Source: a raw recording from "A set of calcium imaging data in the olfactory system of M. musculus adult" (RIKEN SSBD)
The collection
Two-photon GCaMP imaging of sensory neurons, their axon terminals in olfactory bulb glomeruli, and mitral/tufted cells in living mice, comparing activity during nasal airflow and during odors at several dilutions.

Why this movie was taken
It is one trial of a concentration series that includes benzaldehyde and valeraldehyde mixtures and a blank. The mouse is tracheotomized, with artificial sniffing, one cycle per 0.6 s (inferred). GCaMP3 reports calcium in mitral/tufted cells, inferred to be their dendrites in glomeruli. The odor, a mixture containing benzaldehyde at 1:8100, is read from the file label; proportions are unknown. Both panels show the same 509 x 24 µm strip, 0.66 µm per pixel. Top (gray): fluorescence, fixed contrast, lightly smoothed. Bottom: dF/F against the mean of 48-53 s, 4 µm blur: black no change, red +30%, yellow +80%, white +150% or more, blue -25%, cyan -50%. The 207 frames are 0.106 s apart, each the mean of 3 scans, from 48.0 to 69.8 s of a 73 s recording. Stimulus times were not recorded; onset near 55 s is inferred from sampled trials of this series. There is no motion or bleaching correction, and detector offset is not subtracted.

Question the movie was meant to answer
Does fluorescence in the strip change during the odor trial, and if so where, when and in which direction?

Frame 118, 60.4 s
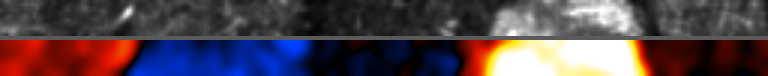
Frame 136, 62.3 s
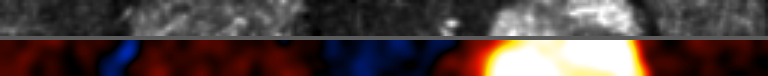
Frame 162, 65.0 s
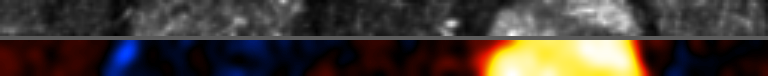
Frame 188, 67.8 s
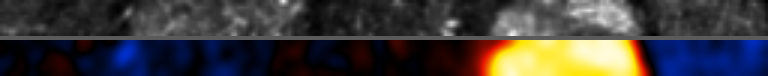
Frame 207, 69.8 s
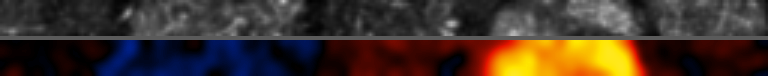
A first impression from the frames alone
An airflow rhythm appears in the excited glomerulus after odor and grows while its mean calcium falls. Measured in the notes: this glomerulus followed airflow by under ±1% before odor, rippled about ±10% on the plateau, and swung about ±14-17% per 0.6 s cycle late, while its mean fell from about +150% to about +85%. Slow calcium clearance alone should not give a growing ripple. Inference: residual odor arriving with each air draw, a lasting gain in airflow sensitivity, or a plateau ripple hidden by GCaMP3 saturation and revealed as the mean falls. A serious alternative is axial movement: relative to its raised fluorescence the late ripple is about ±8-9%, close to the in-phase ±7% swing of the other patch. A bright glomerulus beside dim tissue would also show movement that stayed hidden when it was dim.

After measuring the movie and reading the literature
One excited glomerulus regains a growing airflow rhythm
In one trial in one mouse, a glomerulus of the olfactory bulb strongly excited by a benzaldehyde-containing odor stayed active for seconds and pulsed more strongly with each artificial sniff while its average signal fell; sideways movement is ruled out, but the cause (perhaps lingering odor) was not tested.

What decides the cause cannot be run here: no odor record, airflow pause, reference dye, sensory-terminal recording or replicate benzaldehyde trial. What follows is one event in one glomerulus of one mouse.

Seen. Before odor the glomerulus followed the artificial sniff by 2% of its mean, while three of its neighbours followed by 11-13%. On the excited plateau it rippled about 5%. From about 63 s the ripple grew to 14% while the mean fell from 0.49 to 0.33, and absolute amplitude rose from 0.027 to 0.046. A growing ripple on a falling mean after 63 s was found in 1 of 35 region-trials, this one; growth alone in 3 of 35.

Against a purely local event, three neighbours also regained ripple between plateau and late. After 63 s, however, the suppressed and right patches had stopped growing. Frame averaging lowers this rhythm by 5% at all times and cannot create growth; aliasing of a faster beat is unlikely but needs the raw scans.

Movement is a poor account. The ripple follows the odor-evoked rise, not image gradients, and its phase jumps beyond the glomerulus edge. Local displacement is about 0.05 pixel, up to 0.15 elsewhere, and a planted 0.3 pixel was detected. In 2 of 2 trials where valeraldehyde silenced the glomerulus, ripple fell from 22% to below 1% while other patches kept theirs. Axial movement is tested only through this silence.

The long tail is probably continuing activity (inference). Other regions relax within about 1-1.5 s of odor end, and this glomerulus fell with a 0.47 s time constant in two other trials, against about 13 s here, though inhibition may have hastened those.

Sensor saturation fits the plateau-to-late ratio. At matched brightness on the rise, though, the ripple was only about a quarter of the late value, and a planted ripple would have been seen. The rise is three cycles and some neighbours dipped then too, so saturation may contribute.

Waning residual input, with modulation recovering as drive falls, fits best (about 50%). PMC8059884 reports slow post-odor returns and weaker inhalation coherence at higher concentration; the within-trial growth is what remains new. Against it, other strongly excited regions kept 10-20% ripple, and the onset was slow.

A lasting gain stays possible (about 17-18%). The glomerulus starts at 22-24% in 3 of 3 valeraldehyde trials and at 2-5% in 2 of 2 lower-numbered files. Order is only inferred, and ripple strength shifts both ways in other patches.

The probable source paper was not readable. Decisive tests: odor-free airflow before and after benzaldehyde, nasal odor measurement, and sensory-terminal imaging.

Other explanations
1. Tissue movement, about 6%. Lateral movement is ruled out as the cause; axial movement was tested only indirectly (no reference dye).
- FOR: late fraction and phase are close to the suppressed patch. Small displacements exist: 0.05 px here, up to about 0.15 px in the suppressed patch and process.
- AGAINST: the ripple map follows the odor-evoked rise (R2 0.947), not image gradients (0.009); planted 0.3 px recovered as 0.345; phase jumps from 49 to -172 degrees beyond the edge. Before odor it rippled 2.3% while three neighbours rippled 11-13%. In 2 of 2 trials where valeraldehyde silenced it (Val100, Val300) ripple fell from 22% to 0.4-0.7% while other patches kept 7-20%. In Val2700, with weaker inhibition, it stayed at 19%.

2. Constant rhythm behind GCaMP3 saturation, about 12% alone.
- FOR: a ceiling of 0.5 predicts a late/plateau amplitude ratio of 1.68; observed 1.71.
- AGAINST: at matched brightness on the rise the ripple was 0.013±0.003 against about 0.045 late; a planted 12% ripple was recovered at about 0.042.
- CAVEAT: the rise is 3 cycles, not steady, and the suppressed, middle and right patches also dipped by about a third then.

3. Lasting gain in airflow following, about 18%.
- FOR: 3 of 3 valeraldehyde trials (files 7, 8, 10) start at 22-24%; 2 of 2 lower-numbered files (1 and 6) at 2-5%.
- AGAINST: order is inferred from file numbers; the middle patch changed the other way (10-11 to 2-4%); ripple changes after odor are common in other regions in both directions; focus differs somewhat (Gex image match 0.78-0.80, blank 0.87).

4. Network persistence without odor, about 8%: not separable here. 5. Aliased faster rhythm or other, about 6%.

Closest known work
Nearest opened: PMC8059884 (passages), glutamate onto mouse mitral/tufted glomeruli. Same: 'prolonged increases that returned slowly to baseline after odorant offset', and inhalation coherence falling from 0.86 to 0.56 over a 10-fold concentration rise, with odorant sorption or clearance suggested for odorant differences. Left as new: the rhythm growing within one trial during the post-odor decline, in calcium; not seen in the passages read.

PMC3610170 (passages): GCaMP2 mitral/tufted glomeruli follow breaths, also in clean air; no growing post-odor ripple in the passages read.

PMC7378796 (passages): baseline sniff-locking of OSNs and mitral/tufted cells; change after odor not found in the passages read.

PMC13116878 (passages): stable, partly airflow-driven basal activity; no per-cycle change after brief odor in the passages read.

PMC6597857 (opened, only methods matched): artificial inhalation dynamics.

PMC4672005 (passages): concentration and adaptation change mitral/tufted responses; not post-odor.

PMC5890244 (passages): benzaldehyde is an M72 ligand; this glomerulus is unidentified.

Not opened: PMC3761593 odor afterimage (not in the collection) and Matsumoto 2009 persistent discharge; titles known only from citations.

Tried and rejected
- Lateral movement (planted-shift control), edge-only ripple, clipping and repeated frames (minimum frame difference 4.98, mean 6.0): rejected.
- Axial movement: disfavoured indirectly, because the ripple is missing when the glomerulus is dim or silenced.
- Saturation alone: disfavoured at matched brightness.
- Sensor clearance: disfavoured by off-times.
- Field-wide post-odor growth: partly present from plateau to late, not matched by the suppressed or right patch after 63 s.
- Cannot be run here: reference dye, airflow pause, odor measurement, sensory terminals, raw 28 Hz scans.
- A first registration script failed and was replaced; search limit reached.

